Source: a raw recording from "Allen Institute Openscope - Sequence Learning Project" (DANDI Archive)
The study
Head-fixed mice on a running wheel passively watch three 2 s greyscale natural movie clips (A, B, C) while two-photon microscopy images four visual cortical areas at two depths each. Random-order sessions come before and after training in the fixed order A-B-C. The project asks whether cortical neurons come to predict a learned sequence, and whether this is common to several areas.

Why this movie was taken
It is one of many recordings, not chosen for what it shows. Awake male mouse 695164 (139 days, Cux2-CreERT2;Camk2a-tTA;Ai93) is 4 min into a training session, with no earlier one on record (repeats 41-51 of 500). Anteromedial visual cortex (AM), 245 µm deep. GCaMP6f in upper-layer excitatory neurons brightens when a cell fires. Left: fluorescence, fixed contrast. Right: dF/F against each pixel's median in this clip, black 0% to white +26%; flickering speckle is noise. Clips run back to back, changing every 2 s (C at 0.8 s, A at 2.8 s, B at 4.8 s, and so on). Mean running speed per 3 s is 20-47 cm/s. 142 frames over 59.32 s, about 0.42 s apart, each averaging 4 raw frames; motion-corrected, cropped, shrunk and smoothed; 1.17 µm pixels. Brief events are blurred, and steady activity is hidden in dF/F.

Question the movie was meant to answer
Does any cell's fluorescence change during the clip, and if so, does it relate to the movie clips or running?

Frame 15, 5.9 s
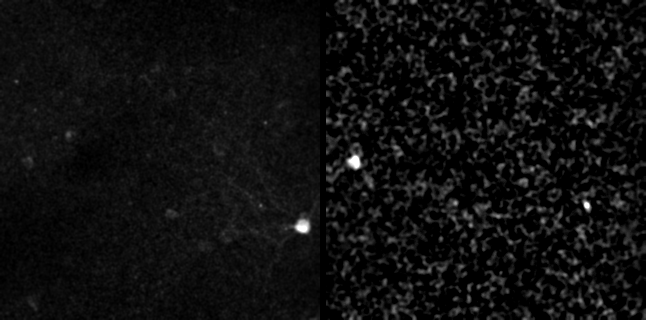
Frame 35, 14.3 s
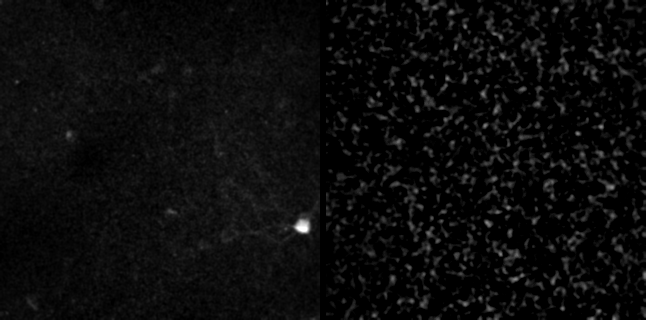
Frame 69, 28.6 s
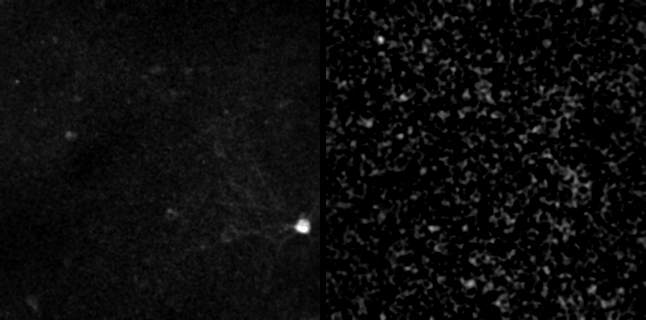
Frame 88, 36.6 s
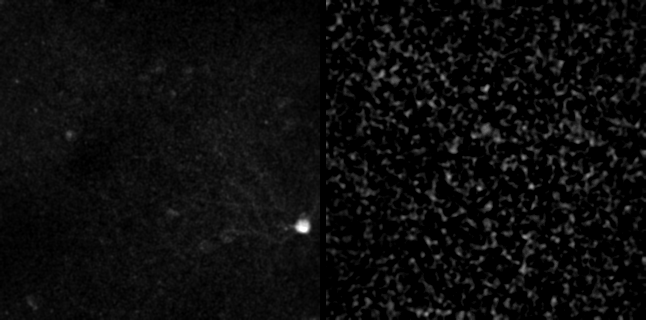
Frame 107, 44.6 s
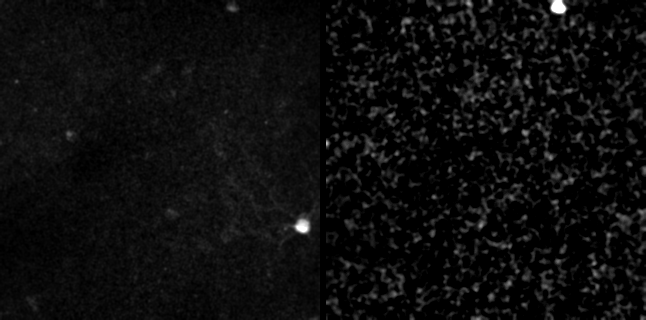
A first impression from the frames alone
Spot-like calcium events on a process that was earlier active along its whole length, possibly compartment-restricted dendritic or spine signals. Frames: at 1.3-1.7 s the arched profile lights up with the beaded process at the lower edge. The spot at 5.0, 5.9 and 6.7 s lies, by eye, on the right limb of the arch seen at 1.7 s. The 57.2 s spot lies roughly 6 µm above the arch's middle, where a small bump is visible at 1.3 s. The beaded process is not obviously active at 5.9 or 57.2 s. The first spot lasts about 3 s, long for GCaMP6f after one brief event. The notes treat these spots as unrelated to the arch. Known: dendrites can show whole-tree calcium from back-propagating spikes as well as local spine or branch events. Inference: one neuron may show both modes here. A crossing axonal bouton or a process of the bright neuron remains possible at 1.17 µm pixels.

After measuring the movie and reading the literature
Flashing spot probably sits on a neighbour's branch
A tiny spot that lit up beside an arched nerve fibre is probably not part of that fibre: it sits at a bump on a neighbouring bright neuron's branch, lit up again at the same place five days later, and showed no clear flash in any of the fibre's seven events, though whether it is a spine or a touching nerve ending is untested.

Two compact flashes beside an arched process were read as one neuron showing both whole-process and compartment-restricted calcium. The flashes are there; assigning them to the arch is not supported. Which cell owns the first spot, and whether it is a spine or a bouton, could not be tested with these pixels.

The first spot is bright for seven frames (5.0-7.6 s), peaks near z 14 and 50% dF/F, and holds its position. Image shifts never exceed 0.3 px and the bright neuron's arbor does not brighten with it, so motion does not explain it. The stepped decay suggests several events merged by frame averaging.

After registration the arch's right limb runs 4 px (4.7 µm) from the spot, although its faint edge comes within 2 px. The spot falls about 2 px from the axis of a thin branch of the bright neuron, at a small one-sided bump seen in 3 of 3 sessions of this mouse.

Two later sessions show the same field. In 7 of 7 arch events the beaded process fires too (correlation 0.89-0.96), while the spot stays at or below z 2. In 2 of 2 spot events, five days apart and within about 0.1 px of each other, the arch is silent. The third session has no spot event.

Some measurements go the other way. The spot is slightly positive in all seven arch events (mean 4.4% dF/F), more than 89% of equally near control discs; a shift test gives p = 0.09. Blur probably explains it, since arch events are 21-54% and the spot's own 40-50%, but a weak shared signal remains possible. The bright soma rose 2-3% in the first spot event, not in the second.

The best reading is a spine on the bright neuron's branch, with no detectable rise in the adjacent branch; about 55%. A touching bouton is about 35%. The second spot is a single frame of z 7; a weaker signal at the same place in 15576 suggests a real site, owner unresolved. Neither spot can be related to the clips or running: spot 1 followed one of ten B onsets, and in 15592 began during grey.

Isolated spine activity is well known: in L2/3 of motor cortex about 30% of spine activity was independent of the soma, while independent branch activity was rare (PMC6821494). Boutons on one axon can also differ (PMC12488484). The record does not mention the event, and I found no source paper. What remains new is small: one mouse, two events, one site found again across days. Raw-rate traces and a high-zoom stack would settle it.

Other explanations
1. Local event on the arch's own dendrite or its spine (first reader). For: faint arch contour 1.4-2.0 px away; mean +4.4% dF/F in arch events, slightly above most near controls, p = 0.09. Against: 4 px off the limb, no clear flash in 7 of 7 arch events though its own events are 0.4-0.5 dF/F, arch silent in 2 of 2. About 8%.
2. Axonal bouton apposed to the bright branch, or a crossing process. For: other axon-like beaded processes in view, 1.17 µm pixels. Against: no other pixel was strongly co-active in both spot events (next best z about 2.7, noise level), and a bump at the place in 3 of 3 sessions, though a bouton could make that bump. About 35%.
3. Bouton-specific event on the arch or bead axon (kind reported in PMC12488484). Against: most transients would be shared; 0 of 7 clearly are. About 2%.
4. Noise, motion or processing. Spot 1: below 1% (seven frames, z 14, recurrence). Spot 2: about 15%, single frame. Averaging four raw frames, shrinking and smoothing could merge several brief events into one long one and blur spine with bouton; it could not by itself place the same event at the same point in two sessions.
5. Clip- or running-driven. Spot 1 follows 1 of 10 B onsets by about 0.2 s; in 15592 it starts in grey before A. Two events: untestable.

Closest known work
PMC6821494 (Kerlin 2019; opened passages), the nearest: mouse motor cortex, soma, dendrites and single spines imaged together; about 30% of spine activity independent of the soma, independent L2/3 branch activity rare; a caption notes 'independent spine activity'. Same: isolated spine-scale transient with no adjacent branch rise, awake mouse. Differs: resolved spines of known owner, in a task; here AM, coarse pixels, inferred owner, two events. Left as new: only the area and the recurrence at one site after five days in a population recording.
PMC12488484 (opened passages): corticostriatal boutons on one axon share most transients but show private ones; relevant to rival 3.
Not opened, abstracts only: PMC6974354 (L5 V1 tuft-soma coupling), PMC8979587 (branch-specific failure of calcium entry in L2/3), PMC10192216 (OpenScope somata and dendrites over days).

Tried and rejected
Spot 1 as the arch's right limb (profiles; seven arch events). Spot 2 as the bump seen with the arch. An axon with many in-plane boutons (no strong co-active pixel). Whole-arbor brightening from axial motion (none beyond z 1.8). Blur from the arch as the whole cause of the spot's +4.4% in arch events: plausible but not proved (89th percentile of near controls). Decay-time comparison not possible: 0.42 s frames and a stepped decay. Soma centre compromised (12% at the display ceiling); unsaturated soma pixels tested in a check. In 15576 the soma rim is contaminated by a second active cell. The first registration attempt failed on a library argument and was rerun.

